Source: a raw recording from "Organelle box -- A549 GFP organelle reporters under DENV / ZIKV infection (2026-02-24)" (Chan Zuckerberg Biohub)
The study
Live A549 human lung adenocarcinoma cells, each well carrying one GFP-tagged organelle marker, were imaged in 3D every 6 hours on a spinning-disk confocal in two uninfected replicate wells, one dengue-infected well and one Zika-infected well. The collection allows organelles to be compared with and without infection.

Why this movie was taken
It is one of 17 uninfected control fields (wells A3 and B3) for this marker, alongside 9 dengue and 9 Zika fields; it was not chosen for what it shows. Left: GFP-tagged VPS35, a retromer/endosome marker, as a maximum projection that may not span the full cell depth, reduced in size, gamma 0.7, brightest parts may saturate. Right: label-free phase of the same field, one plane, reconstructed from brightfield. Scale 0.352 µm per pixel. There are only 4 frames, at 0, 6, 12 and 18 h after the first, so cells can move, divide or detach unseen. No virus was added to this well. Contrast is fixed; bleaching, drift and focus are uncorrected. Machine-predicted nucleus and membrane channels are not shown.

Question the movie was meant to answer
How do the distribution and brightness of VPS35, and the number and shape of the cells, compare across 18 h without virus, as a baseline for the infected wells?

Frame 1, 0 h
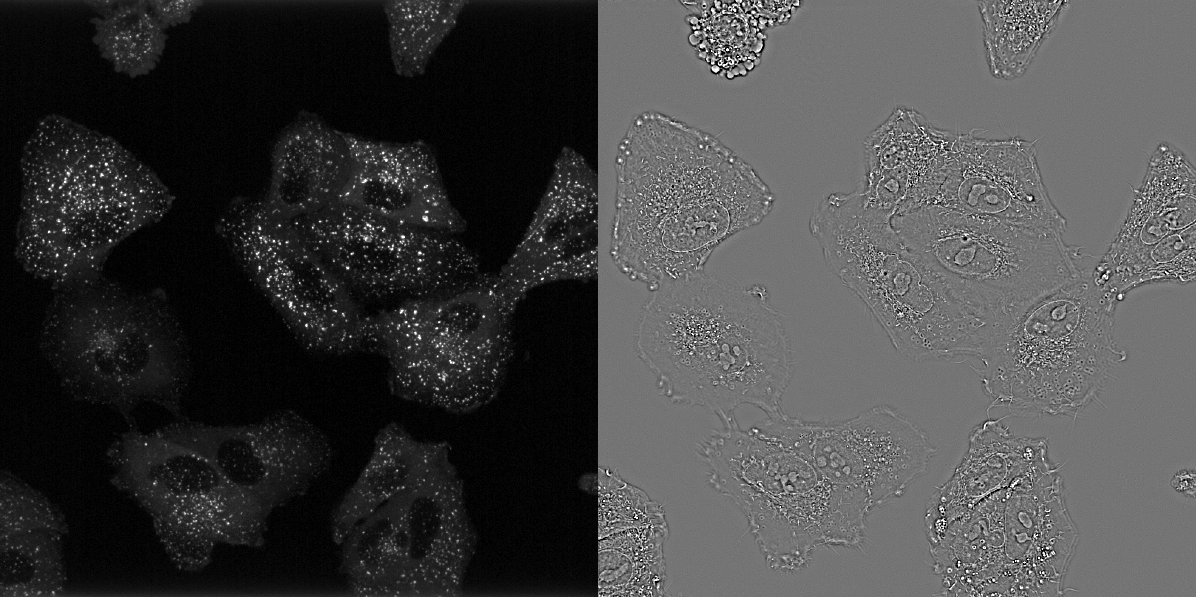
These A549 lung carcinoma cells are sorting endocytosed membrane proteins, and VPS35-GFP reports where that happens. VPS35 is the scaffold of retromer, a cytosolic complex that, in work on other cells, is recruited to endosomes by Rab7 and sorting nexins [PMC6031384]. There it packs receptors and transporters into tubules bound for the Golgi or plasma membrane, sparing them from lysosomal degradation. Cells therefore hold two pools: bright endosome-bound retromer and a diffuse cytosolic reserve. This virus-free well asks how much those pools, and the cells, change over 18 h on their own.

At the start, most cells are well-spread and in interphase, flattened singly or in small islands, with intact nuclei and prominent nucleoli in phase. Many discrete VPS35 puncta fill their cytoplasm, often denser beside the nucleus, over a faint cytosolic haze that is weaker in the nuclei. Puncta overlying nuclei probably sit above or below them, flattened together by the projection. Neighbours differ markedly: the central island carries many bright endosomes, while a spread cell to its left is dim, with fine puncta gathered near its nucleus. Unequal tagged-protein expression probably contributes, although cell thickness could too. A rounded cell at the top edge is heavily blebbed and touches a second blebbed cell. It still holds bright VPS35 puncta, so it could be dying, but two daughters respreading after division would look similar. The uninfected baseline already includes such cells.

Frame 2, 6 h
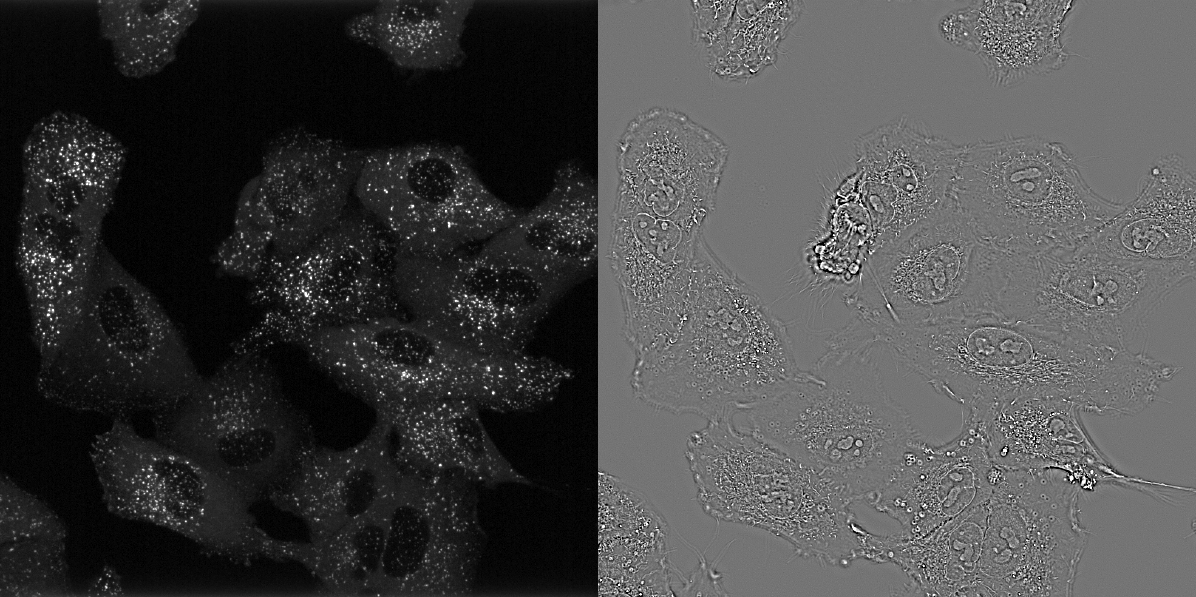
The cells have migrated, reshaped and spread against one another, so the separate islands now form a looser, nearly continuous patch enclosing cell-free gaps, and cells cover about half of the field instead of nearly two fifths. One lower cell trails a long thin process, probably a tail that stayed attached as its body moved. At the left, an elongated pair of touching nuclei occupies the place of one broad cell. Each nucleus is only about half to two-thirds the area of the earlier single one, and VPS35 endosomes lie on the far side of each, as expected of two daughters. Division is therefore likely, although six hours prevents tracing most identities. The blebbed cell at the top edge is gone, with flatter cells in its place, so my suggestion of dying is weakened: it may have been blebbing transiently, for instance around division.

Retromer remains on numerous endosomes, with puncta about as large and bright as before. In several cells they cluster beside the nucleus, leaving wide peripheral cytoplasm with mostly haze. Some cells already showed this at 0 h, and across the field the grouping is at most slightly stronger. In other cells, dynein draws retromer-bearing endosomes toward the microtubule-organizing centre [PMC2714578]; shape change could contribute here. A compact, rough-textured cell at the island's edge still has VPS35 puncta.

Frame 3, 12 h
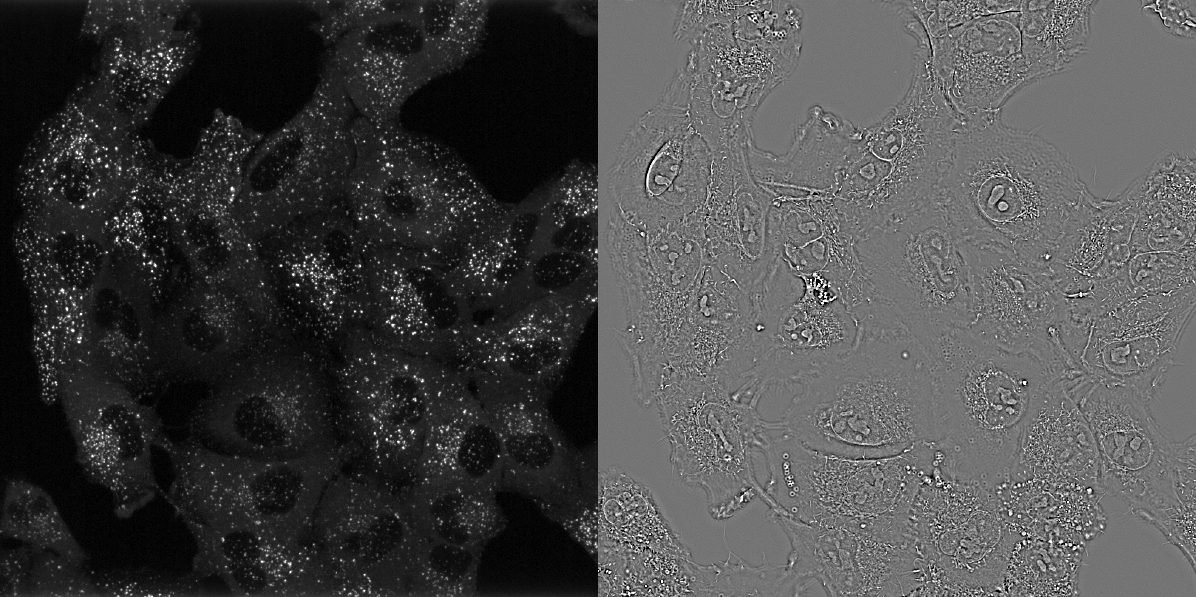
The cells have closed most of the gaps between them, and the left-hand group and central island now form one nearly continuous sheet covering about two-thirds of the field. Cells have spread and moved into the former clearing, bringing VPS35-positive endosomes with them. Roughly half again as many nuclei are visible as at 6 h. A549 cells average about 21 h between divisions [PMC4964947], which would add only about a fifth in six hours, so division alone probably cannot explain this. Immigration probably contributes, although several touching pairs of nuclei suggest recent divisions too. No clear mitotic cell is caught.

Retromer stays on discrete endosomes despite the crowding. Some cells pack bright puncta tightly beside the nucleus, while neighbours carry sparse or fine ones. That variation weakens shape change as a sufficient explanation for the clustering, and expression or trafficking state probably matters too. Puncta stay as bright as before, and their number per area of cell holds steady, so endosomal retromer keeps pace with the growing sheet.

The compact, rough-textured cell is no longer recognizable. A small dense body now lies among flatter cells nearby, perhaps its remnant, but the cell could equally have spread, divided or detached.

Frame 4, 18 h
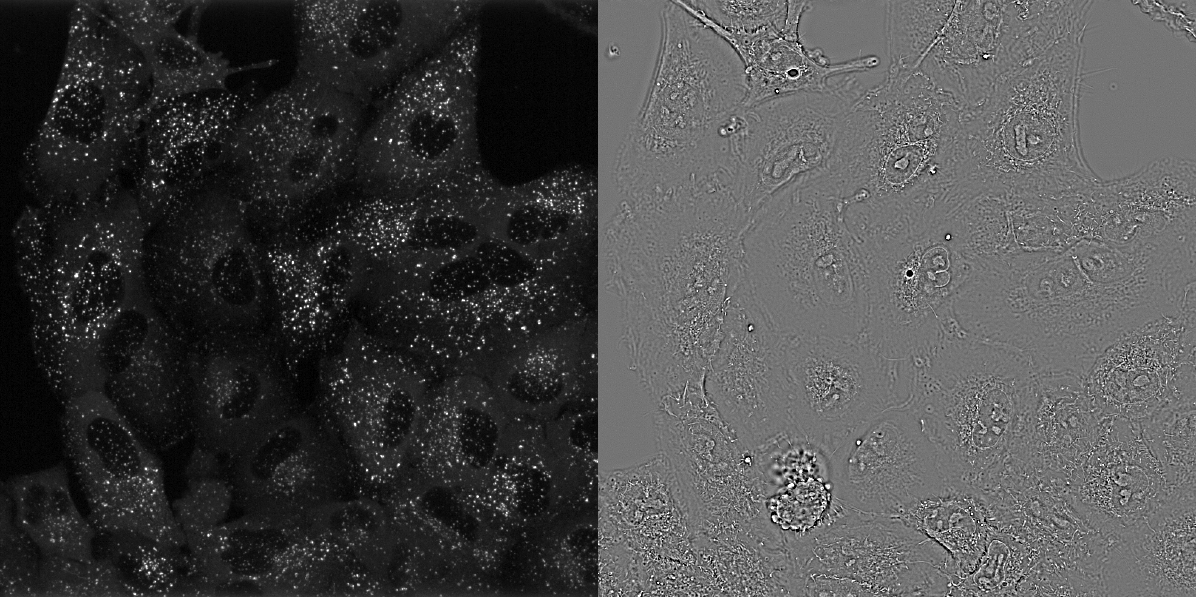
The cells have filled the last large clearing inside the sheet, where flat cells now bridge the upper-left and upper-central groups; open substrate remains mainly along the outer edges. The visible nuclear count looks roughly unchanged since 12 h, so this closure probably owes more to spreading and rearrangement than to division.

Retromer keeps the same cell-to-cell pattern. A central cell still packs bright VPS35 endosomes against its nucleus, beside a broad neighbour with only fine, dim ones. If these are the same cells, each holds its own level for hours, favouring stable differences in expression or trafficking over passing shape changes. Puncta are less than a tenth dimmer than at 12 h, which thinner, flatter cells or focus could explain.

Not every cell is flat. Low in the sheet, where spread cells lay at 12 h, two rounded, blebbed bodies now touch, one partly out of focus. They carry diffuse VPS35 with only fine, dim puncta and no evident nuclear gap. They could be daughters late in division, since blebs form at the poles of dividing cells [PMC8065111], or one apoptotic cell breaking up; a single frame cannot decide. At the top, another cell has become narrow and spiky, probably retracting or migrating. Occasional such cells therefore belong to the virus-free baseline.

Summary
Retromer cycles between cytosol and endosomes, where work in other cells shows it rescues membrane proteins from lysosomal degradation. VPS35-GFP shows both pools throughout: bright puncta over a faint haze, with weaker signal in the nuclei. At 0 h the A549 cells are mostly well spread, singly or in small islands, with many puncta in the cytoplasm, dispersed in some cells and gathered beside the nucleus in others. By 6 h they have migrated and reshaped into a looser patch, and one broad cell has probably divided. By 12 h they form a nearly continuous sheet with roughly half again as many nuclei as at 6 h, probably through immigration as well as division. By 18 h spreading and rearrangement have filled the last large internal clearing with little apparent change in nuclear number. Retromer stays on discrete endosomes, with bright and dim neighbours side by side, while occasional blebbed or retracting cells appear. No mitosis is clearly caught, though two touching blebbed bodies at 18 h may be a late division.

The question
The movie answers this partly. Mean VPS35 signal within cells falls only about an eighth over 18 h, and bright puncta per cell area drop slightly by 6 h and then hold steady, so prolonged culture alone does not abolish endosomal retromer here. Two other uninfected fields, one from each well, also decline only about a tenth in mean signal. Bleaching, focus and thinner cells could all cause so small a fall. Perinuclear clusters are present from 0 h and do not strengthen clearly with time in any of the three fields. Cell cover rises from about 38% to 50, 68 and 74% of the field, and visible nuclei from about 17 to 21, 31 and 33. That near doubling is close to what division every 21 h would give in A549 cells [PMC4964947], but the jump between 6 and 12 h is faster. Infected wells should therefore be compared at matched density, since clustering or abnormal cells are not specific to virus. Partial projection limits the brightness values. One field with six-hour gaps cannot separate division from migration, and three fields do not define variation between wells.

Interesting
Neighbouring cells differ strongly in VPS35 brightness and puncta at every time. Different tagged-protein expression or endosomal state could explain this. The variation is clear; its persistence within individual cells is uncertain. Tracking every 10 minutes, with antibody staining for total VPS35 and Rab7, would separate these causes.

Some cells gather endosomes beside the nucleus while neighbours disperse them, already in the sparse culture at 0 h, so crowding is not needed. Dynein-driven transport, which retromer's sorting nexins engage in other cells [PMC2714578], might differ between cells, or cell shape and thickness might bring puncta together in projection. My confidence is low to moderate. Full-depth imaging at controlled densities, with centrosome labelling and dynein inhibition, would test it.

The two rounded, blebbed bodies at 18 h have mostly diffuse VPS35 with fine puncta, whereas the blebbed cell at 0 h still has bright ones. Retromer may leave endosomes, or endosomes may scatter or fragment, during division or death; alternatively focus and rounding may hide them. My confidence is low. A DNA label, annexin V, a caspase reporter and a second endosome marker would distinguish these.

